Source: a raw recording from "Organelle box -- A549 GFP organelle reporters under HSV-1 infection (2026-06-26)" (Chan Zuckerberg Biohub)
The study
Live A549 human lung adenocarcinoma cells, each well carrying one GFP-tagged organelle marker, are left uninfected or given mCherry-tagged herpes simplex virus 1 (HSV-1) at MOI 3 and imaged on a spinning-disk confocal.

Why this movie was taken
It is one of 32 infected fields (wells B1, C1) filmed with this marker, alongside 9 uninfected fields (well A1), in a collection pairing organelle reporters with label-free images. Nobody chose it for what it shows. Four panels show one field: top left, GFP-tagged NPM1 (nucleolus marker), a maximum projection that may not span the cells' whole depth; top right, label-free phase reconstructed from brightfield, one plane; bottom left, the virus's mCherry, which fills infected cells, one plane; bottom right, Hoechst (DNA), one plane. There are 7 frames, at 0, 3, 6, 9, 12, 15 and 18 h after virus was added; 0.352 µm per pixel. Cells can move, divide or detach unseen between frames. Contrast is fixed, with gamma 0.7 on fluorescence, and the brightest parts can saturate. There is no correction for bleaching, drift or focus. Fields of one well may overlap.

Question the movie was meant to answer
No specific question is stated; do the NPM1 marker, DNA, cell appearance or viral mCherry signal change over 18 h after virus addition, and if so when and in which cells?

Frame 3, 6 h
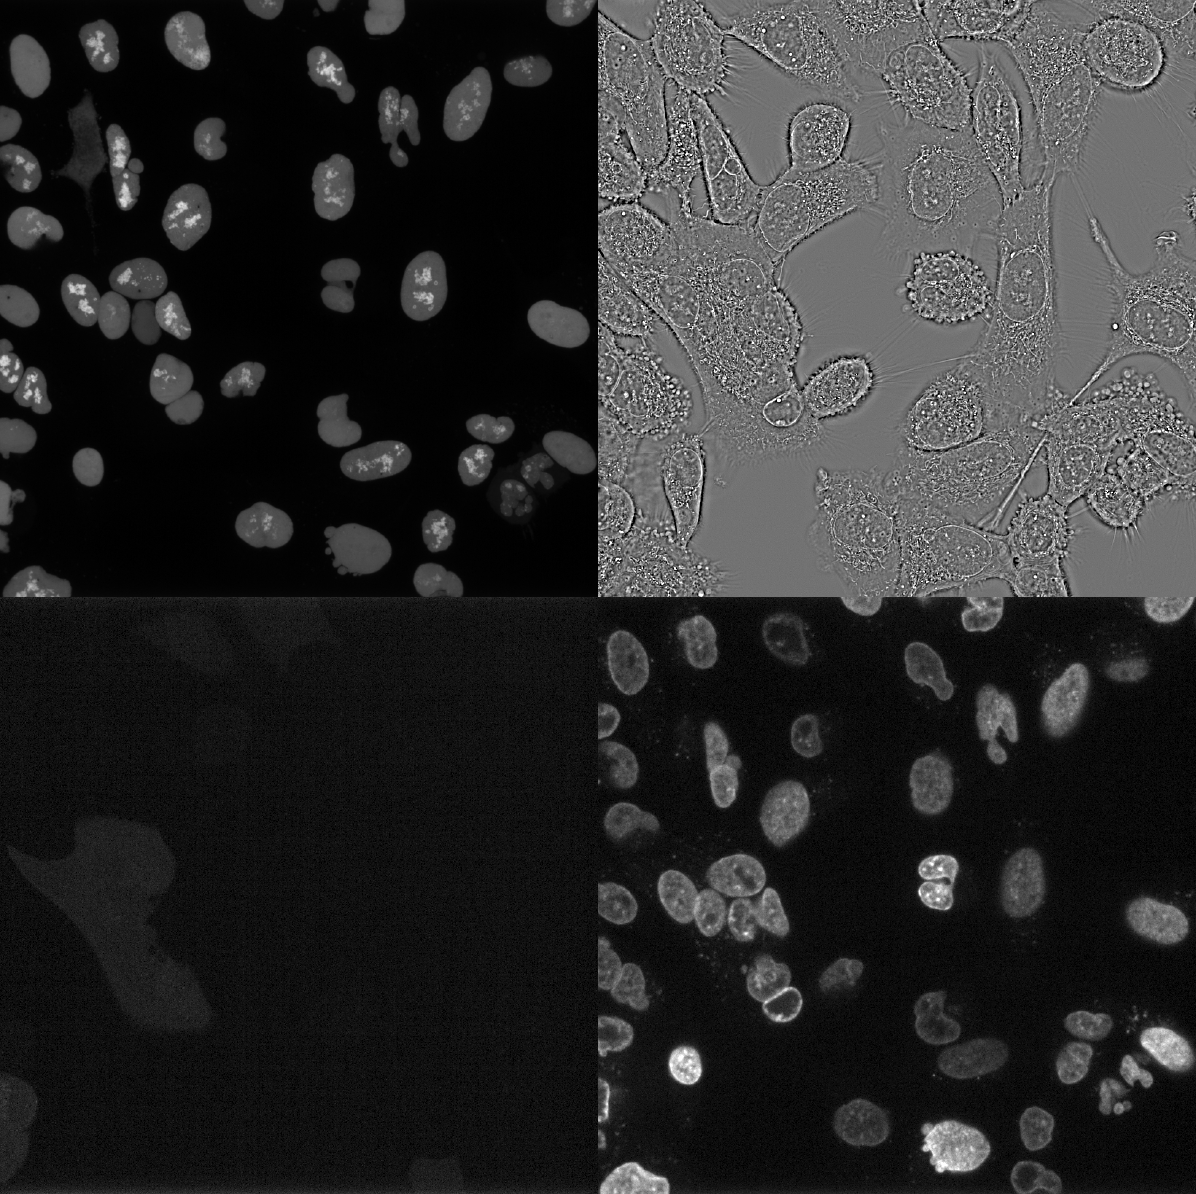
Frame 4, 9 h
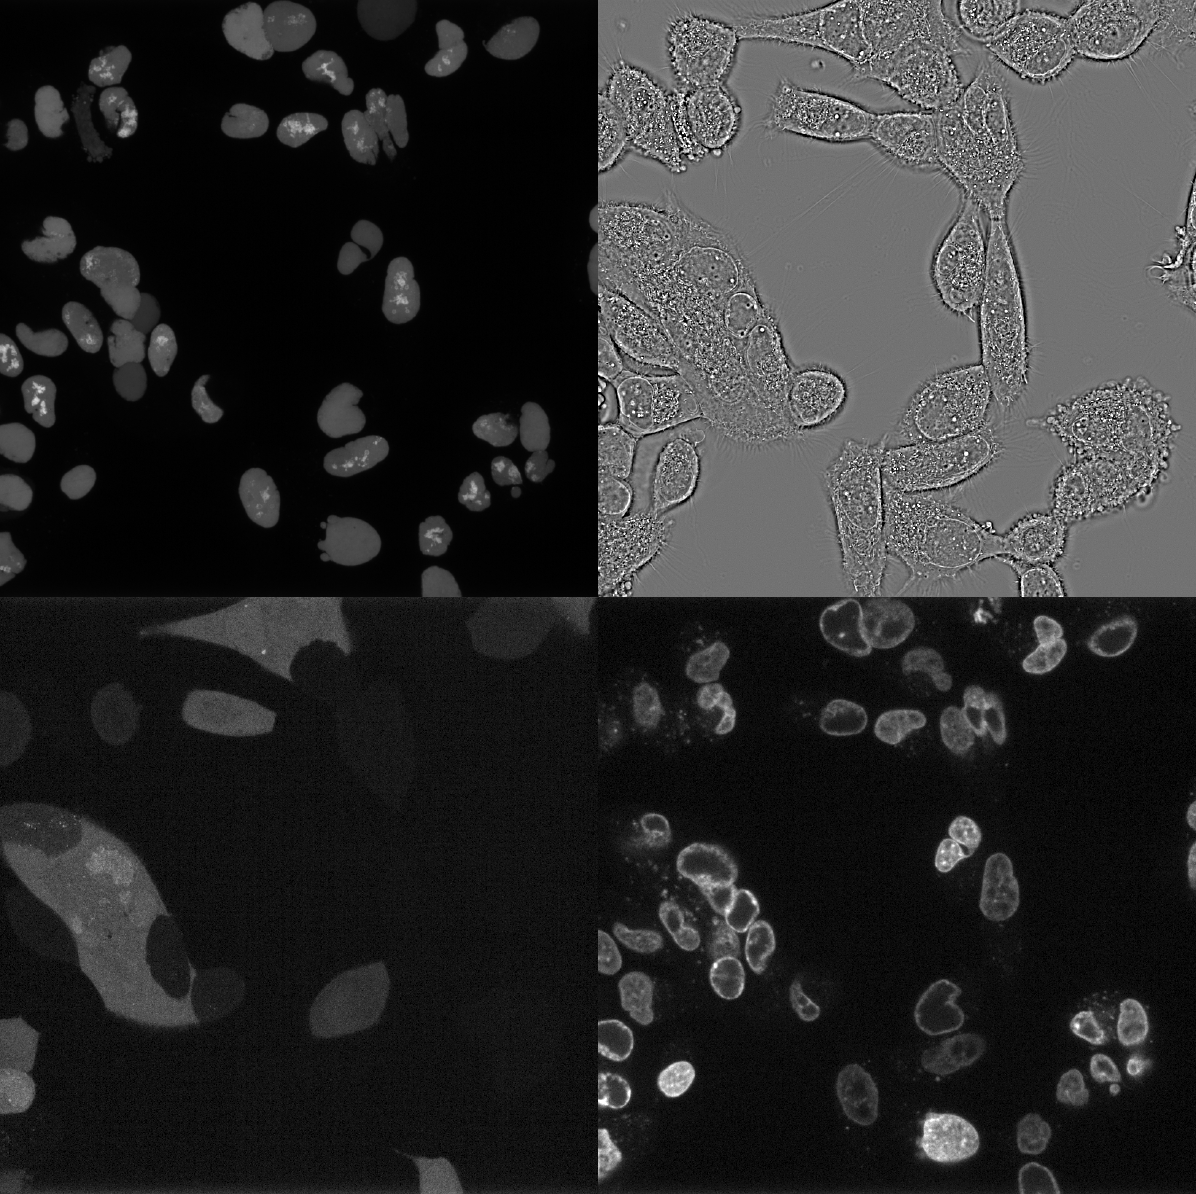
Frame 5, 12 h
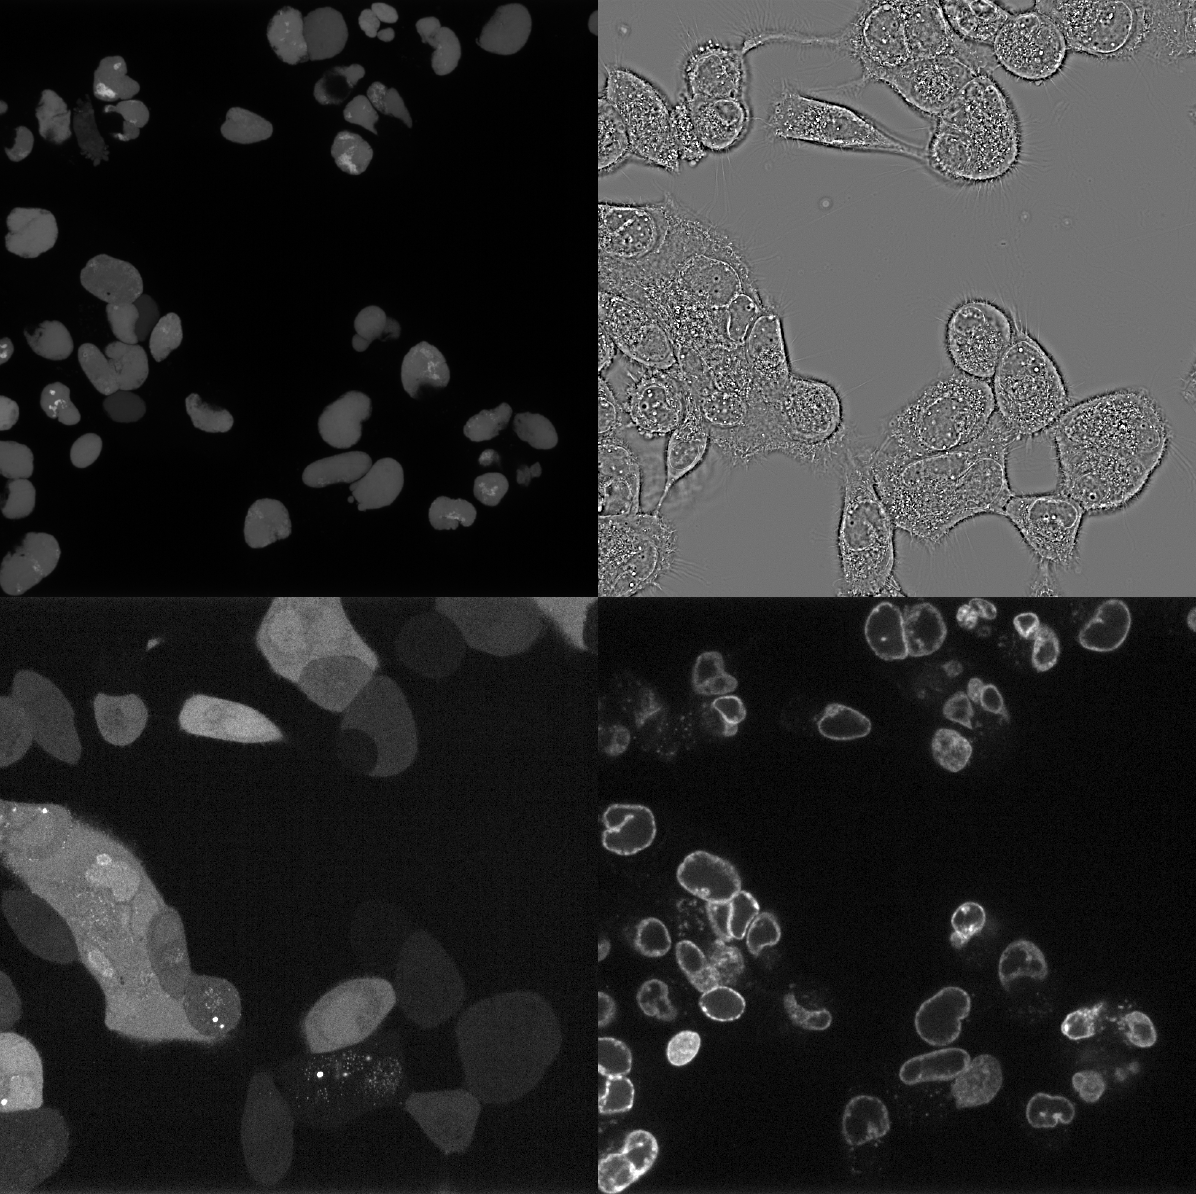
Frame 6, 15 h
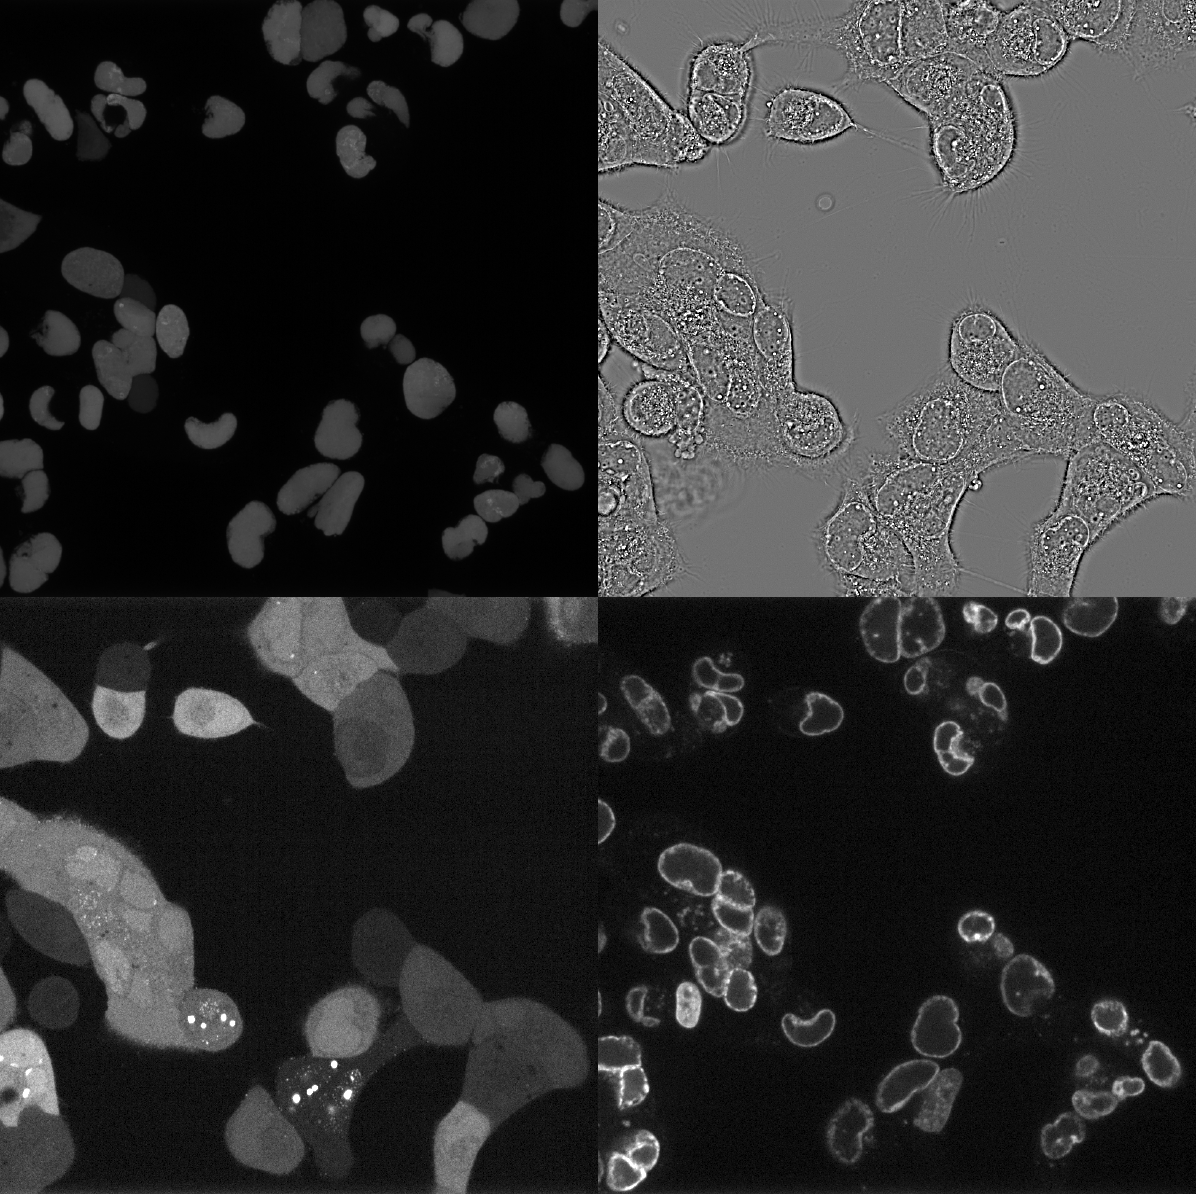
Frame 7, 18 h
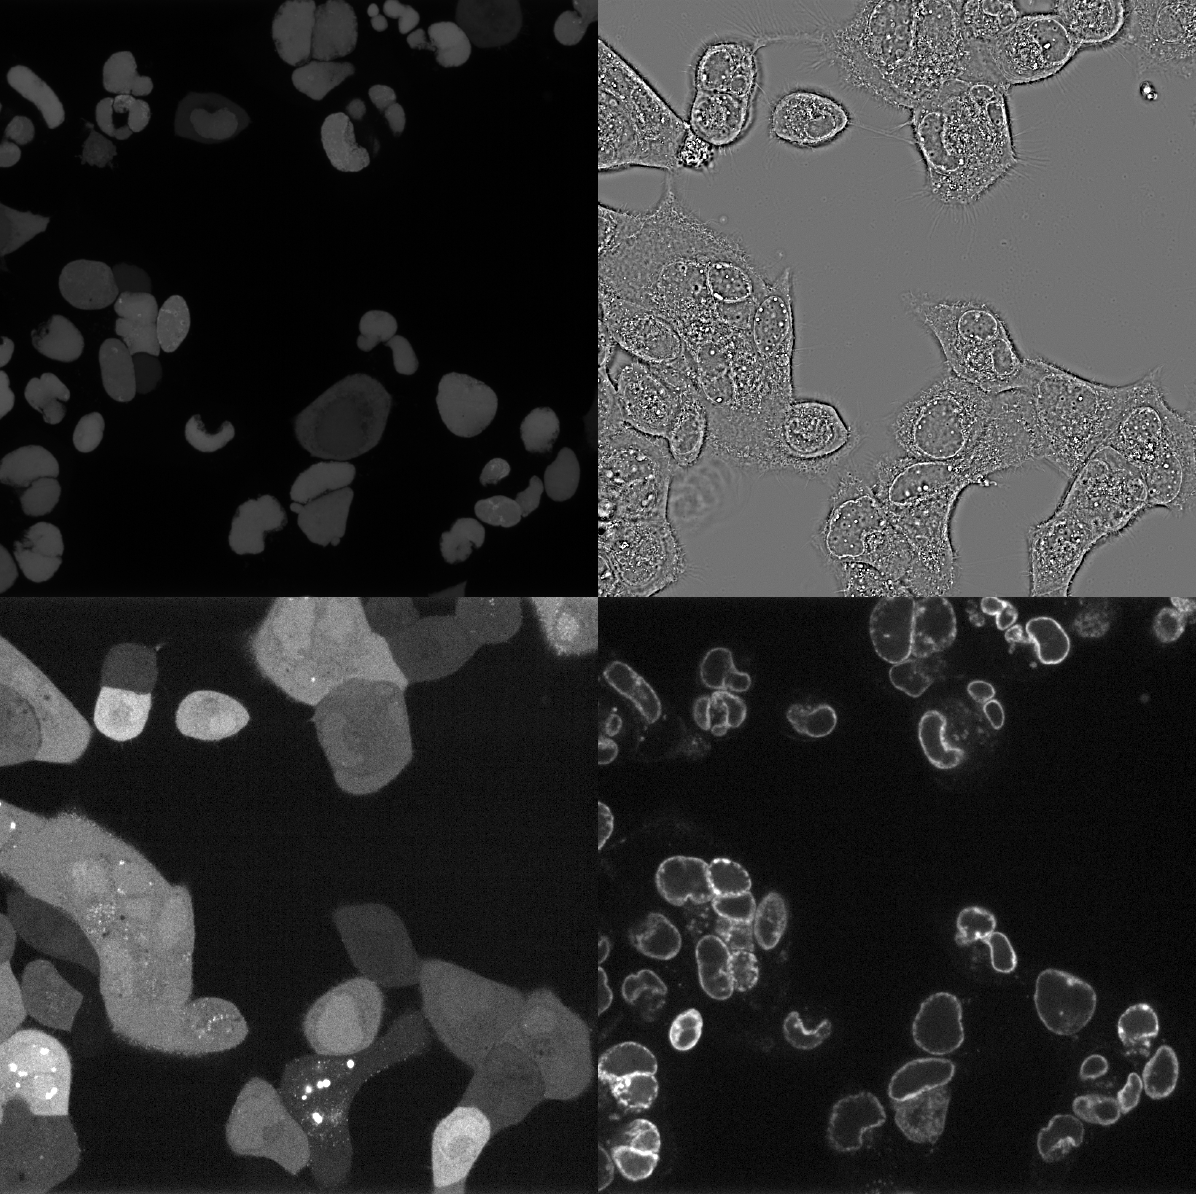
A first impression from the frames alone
Late in infection NPM1 fills the cytoplasm and leaves the nucleus no brighter or even darker, while a chromatin rim remains. Seen: NPM1 was confined to the rounded cell's nucleus at 15 h. By 18 h it fills the cytoplasm, and the nucleus appears as an oval no brighter than its surroundings and probably darker. The cell at the syncytium's upper edge already had this inverted pattern at 15 h, while the teardrop cell is only partly changed. Known: in HSV-1-infected Vero cells electron microscopy found dilated nuclear pores at 12-16 h (PMC6584977). Inference: simple leakage should stop at equal concentrations, so a darker nucleus would also need loss of nuclear binding sites, exclusion by viral compartments, or export. Most neighbouring nuclei keep their NPM1, so the switch takes less than 3 h per cell and is not synchronous.

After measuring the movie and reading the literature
Late herpes infection spills nucleolar protein into cytoplasm
By 18 h of herpes simplex infection a small minority of cells (roughly 12 measured among about 172 infected nuclei in four fields) had let the nucleolar protein NPM1 out of the nucleus to fill the whole cell, and in 5 of 13 such cells it was clearly a little weaker inside the nucleus than outside.

The decisive tests could not be run: there is no single-plane GFP, lamin label, inert large nuclear protein or export inhibitor. The leak itself is therefore shown, its cause is not, and the small inversion is less secure than the leak.

NPM1 normally sits in nucleoli. HSV-1 is already known to redistribute it through viral UL24 (PMC3019417). Here some cells go further. In the rounded cell, nuclear NPM1 fell from 150 to 55 linear units between 15 and 18 h while the cytoplasm rose from nothing to 62.5. The left-edge cell had the inverted pattern by 15 h (60 inside, 88 outside), and the teardrop cell was half way. An overlapping neighbour cannot cause a simultaneous threefold nuclear loss.

Full leak appeared in all four infected fields, across two wells. I measured 13 such cells, 12 at 18 h, against about 172 mCherry-positive objects, roughly 7% (cells picked by eye). In two uninfected fields no interphase cell was seen to invert; cytoplasmic NPM1 accompanied division, although three control crops had no nucleus in focus.

Inversion is not the rule. Seven of 13 cells fell below 0.9 against perinuclear cytoplasm, five wherever cytoplasm was sampled, and six were at or above equality. One of the five looks nearly flat along a line. A maximum projection cannot create the leak, but cell thickness could produce or mask differences of this size.

Nor is the change always one switch. Six cells showed a low leak (N/C 6.5-17), and three of them were fully mixed in the next frame; two other cells went straight from no leak to full leak within 3 h. Just-divided uninfected cells look similar to the low-leak state, so it counts only because these cells were tracked without division.

Total signal went against a simple account: the sum rose in the rounded cell but fell in several others. Projection sums are not true totals, yet loss or degradation may contribute.

I favour late failure of the nuclear barrier, at about 55%. Electron microscopy already shows dilated pores and envelope breakdown in HSV-1 infection (PMC6584977), and mixing predicts end states near equality. The first reader's argument that a darker nucleus requires more than leakage is not compelling, since NPM1 dips at the DNA rim and crowding could exclude a large oligomer. Active export or retention stays open: NPM1 binds US11, and NOP53 moves to the cytoplasm in HSV-1 infection.

What is left as new is the live, cell-by-cell exit of NPM1, with partial and full states. I found no report of it in ten searches, but two primary papers were not opened. The archive's 3D stacks could settle the ratio.

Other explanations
1. Active export or cytoplasmic retention, about 25%. NPM1 shuttles and binds viral US11, which is partly cytoplasmic (PMC4704560). For: 5 of 13 cells clearly below 0.9. Against: 6 of 13 do not invert. Not testable here.
2. Dying cells losing all barriers, about 12%. For: some leaked cells are rounded and some lose GFP. Against: the main rounded and left-edge cells keep mCherry and stay attached.
3. Division, about 3%. Uninfected just-divided cells show the same bright nucleus with faint cytoplasm as the partial-leak state, so that state alone is not specific. Against: tracked infected cells show one nucleus before and after, without condensed chromosomes.
4. Projection or thickness, about 5% for the leak. It cannot make nuclear GFP fall threefold while cytoplasm appears, but it could produce or hide the small inversion.
5. Overlapping cell: rejected for the rounded cell, because nuclear GFP falls at the same time.
6. Saturation or bleaching: cannot create cytoplasmic signal; bleaching could add to falling sums.

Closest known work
NEAREST: PMC6584977 (opened in passages). HSV-1 in Vero cells: pores up to 400 nm at 16 h, nuclear material protruding, envelope breakdown discussed. Same virus, timing and kind of damage; fixed-cell electron microscopy. What is left as new: the live, cell-by-cell exit of a host nucleolar protein, with partial and full states.
PMC3019417 (opened in full): UL24 drives B23/NPM1 redistribution; same protein and virus; no cytoplasmic filling described.
PMC5923502 (passages): nucleolar NOP53 moves to the cytoplasm in HSV-1 infection; same kind of event, other protein.
PMC4704560 (passages): NPM1 binds US11; a possible mechanism only.
PMC10535440 (passages): UL24 background; no late cytoplasmic NPM1 in passages read.
PMC7948757 (passages): live staging of HSV-1 infection, including ICP0 leaving the nucleus; no NPM1 in passages read.
Not opened: Lymberopoulos 2011 (B23/UL24) and Maric 2014 (envelope breakdown), cited in checks.

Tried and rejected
Hoechst-ring N/C failed where nuclei touch or the ring leaves the cell (3.65 for the rounded cell); replaced by hand-placed disks and profiles. Field-level leaked area did not separate infected from control, so no automatic incidence supports the count; cells were picked by eye. One B_1_14 disk missed its cell; redone in a check it gives N/C 1.61 at 18 h, against inversion. The mCherry N/C of 2.5 in the rounded cell is inflated by out-of-plane cytoplasm; the ring gives 1.24. Several control crop positions in a check were misplaced and showed only ordinary nuclei. My earlier claim of conserved total GFP is withdrawn as a general statement. That same B_1_14 cell looks fully leaked by 9-12 h, so onset is not strictly after 15 h. Spiky GFP-filled cells with little mCherry were excluded from counts.

